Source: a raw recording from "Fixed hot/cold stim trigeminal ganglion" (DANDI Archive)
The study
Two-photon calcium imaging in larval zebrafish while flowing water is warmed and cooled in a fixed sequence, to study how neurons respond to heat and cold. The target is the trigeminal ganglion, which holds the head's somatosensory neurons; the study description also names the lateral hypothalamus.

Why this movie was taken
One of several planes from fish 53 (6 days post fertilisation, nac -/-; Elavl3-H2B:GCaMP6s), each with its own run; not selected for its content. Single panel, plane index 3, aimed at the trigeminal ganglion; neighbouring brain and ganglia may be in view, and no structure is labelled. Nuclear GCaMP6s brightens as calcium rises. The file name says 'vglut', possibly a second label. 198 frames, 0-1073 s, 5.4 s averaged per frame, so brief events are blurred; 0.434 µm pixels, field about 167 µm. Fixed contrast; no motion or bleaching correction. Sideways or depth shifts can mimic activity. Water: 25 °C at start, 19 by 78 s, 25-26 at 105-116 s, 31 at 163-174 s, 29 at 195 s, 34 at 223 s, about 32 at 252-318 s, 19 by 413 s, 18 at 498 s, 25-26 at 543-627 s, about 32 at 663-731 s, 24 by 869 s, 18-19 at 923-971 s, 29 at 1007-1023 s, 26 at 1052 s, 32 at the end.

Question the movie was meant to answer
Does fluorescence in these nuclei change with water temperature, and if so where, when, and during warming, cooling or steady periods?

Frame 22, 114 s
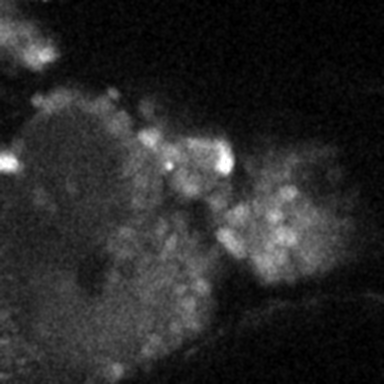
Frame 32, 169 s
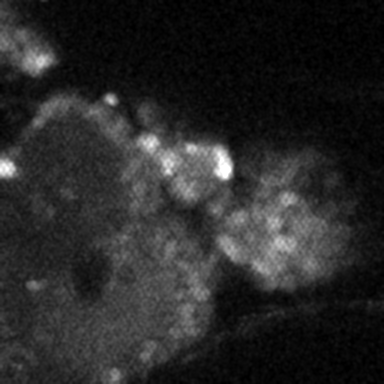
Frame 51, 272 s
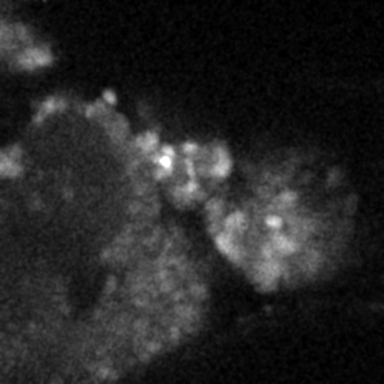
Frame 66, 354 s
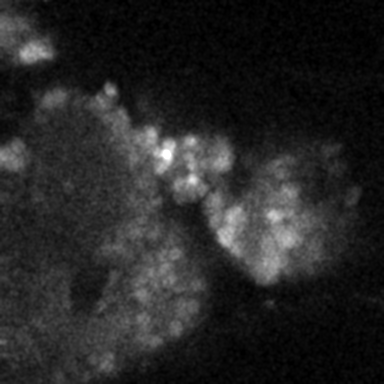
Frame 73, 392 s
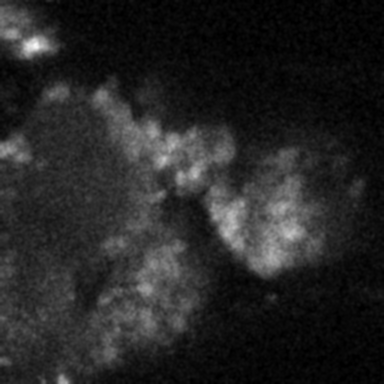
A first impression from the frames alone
An unidentified cluster outside the brain keeps its signal high through every cold period. The cluster brightens as the water cools past about 25-21 °C, stays intense through about 100 s at 18-19 °C in the second cold period, and dims on rewarming, in all three cold periods. The brain and ganglion show no equivalent general rise. Three repeats and a tonic time course make it the most reliable thermal response here, yet the experiment was aimed at the ganglion and nothing in the background names this structure. Its nuclei may be peripheral cold sensors or may receive cold-driven input. The field slides with temperature and the cluster is cut by the field edge, so position could contribute.

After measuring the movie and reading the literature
Part of a side cluster brightens in cold
In one zebrafish larva, part of a small unidentified cluster outside the brain brightened about 1.5- to 2-fold in every cold period, more than its neighbours and more than the accompanying shift of the head seems to explain, but why it brightens was not tested.

What could not be tested comes first. These files have no calcium-independent label, no volume tracking and no silencing, so cause and mechanism are open. In planes 2, 3 and 5 the tissue positions held in the cold are never visited above 24 °C, so brightness and position cannot be separated within those movies.

Within that limit, the small group of nuclei outside the brain does brighten in the cold. Its core reaches 1.6-1.8 times the 25 °C plateau in 3 of 3 cold periods of the main movie, while brain and ganglion averages stay within 4 %. Two other planes of the same larva repeat it, making 9 of 9 cold periods in 3 of 4 planes; plane 5 shows no rise against the plateau. The rise is half complete near 21-23 °C and gone by about 24 °C on rewarming.

The head moves with temperature (17 px, r -0.96), so I compared cold frames with the anatomically closest warm frames from other planes, leaving the cluster out of the match. Plane 3 in the cold exceeds matched plane 2 by over 1.2-fold in 37 of 38 frames (medians 1.37-1.52); plane 2 exceeds matched plane 3 in 38 of 38 (1.61-1.68). In plane 0, where positions do overlap, two spots exceed matched frames in 36 and 38 of 38, while their two neighbours do so in 7 and 6. These frames sample only three cold periods of one fish per movie. The matches are good, not perfect (r 0.89-0.96), and some neighbouring tissue rises 1.1-1.5 fold. Movement therefore adds to the signal but probably does not make it. Averaging 13 frames could merge nuclei, but not create rises this long.

The first reading is narrowed in three ways. Only part of the cluster responds. The response falls from 1.86 to 1.46 in the long cold period, but the view changes then too, so this may be drift rather than adaptation. And in plane 0 and fish 79, nuclei in the ganglion and middle group also brighten in cold (7 and 4 patches), so the cluster is not unique. No other fish is a clear replicate: in fish 79 it is off the edge, and in fish 98 one nucleus in a roughly similar place has a different time course.

The best reading is a real calcium rise in part of a peripheral cluster in one larva. That the cells are sensory neurons, that they sense cold themselves, and which ganglion they belong to are inferences. The nearest paper I opened shows cool-activated neurons in a non-trigeminal head ganglion of the mouse. No source paper was found, and the record reports no results. What may be new is the place, in zebrafish; an atlas match and a second fish are needed.

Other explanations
1. Depth or sideways shift alone, about 13 %. For: drift follows temperature; cold positions are not visited in warmth in three of four planes; part of the cluster and plane 5 are position sensitive; the decay in cold 2 coincides with a changing view. Against: cross-plane matching leaves 1.4-1.7 fold, and plane-0 neighbours mostly stay flat. Cold plane 5 against warm plane 3 gives 0.67-0.70, so the measure does register depth-driven brightness, but at a poor match (r 0.66).
2. Direct effect of cold on indicator brightness, about 4 %. For: neighbours rise 0-30 %. Against: selected spots double while brain and ganglion averages stay near 1.0 in the main movie. Not excluded for a small part of the rise.
3. Real calcium but not thermal sensing (movement, flow or viscosity, central drive): not testable here; perhaps 30 % within the best explanation.
4. The responding spots are one part of a wider cold-responsive population of ganglion cells rather than a special structure; about 65 %, compatible with the best explanation. For: other cold-bright patches in plane 0 (7) and fish 79 (4); those patches were not depth-matched.

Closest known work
PMC3765683 (opened), the nearest: mouse Grueneberg ganglion neurons, outside the trigeminal ganglion, are activated by cool temperatures. Same: cooling activates cells of a separate head ganglion. Differs: mouse, nasal organ, molecular work; no homology claimed. Left as new: a cold-associated rise in a non-trigeminal head cluster of larval zebrafish, in one fish.
PMC6415755 (opened at keyword passages): zebrafish V, VII, IX and X ganglia carry somatosensory, chemosensory and viscerosensory input; candidate identities only, no temperature data seen.
PMC13121368 (opened at keyword passages): whole-brain mapping in zebrafish that excluded facial-glossopharyngeal and lateral line ganglia; no cooling result in the passages read.
PMC10790314 (not opened, abstract only): jugular-nodose calcium imaging, other stimuli.
A recalled larval zebrafish heat-circuit paper was not available (id guessed) nor found: a lead only.

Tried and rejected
Pure drift or focus as sole cause: disfavoured, not excluded, by matching across planes and periods. 'Whole cluster responds': rejected. 'Adapts at constant cold': withdrawn, because the view changes at the same time. 'Plane 5 is a clean negative': withdrawn, since the answer depends on the baseline (about 1.0 against plateau, 1.3-1.4 against matched frames). 'Fish 98 replicates it': not claimed. Linear extrapolation of warm-period position gives 1.45-2.0 for responding spots but also 1.16 and 1.35 for neighbours and needs extrapolation in three planes, so it carries little weight. ROI slip: tracked maximum agrees. Saturation: negligible and would only understate the rise. Bleaching: the third cold period is about as bright as the first. Averaging and smoothing: 13 raw frames (5.4 s) and 1.2 px blur cannot create a rise lasting tens of seconds to 100 s, but they can merge neighbouring nuclei and mix frames during movement, so single-nucleus claims are limited. One fixed plane per movie leaves depth unobserved. Not attempted: raw-rate motion estimation, atlas registration.

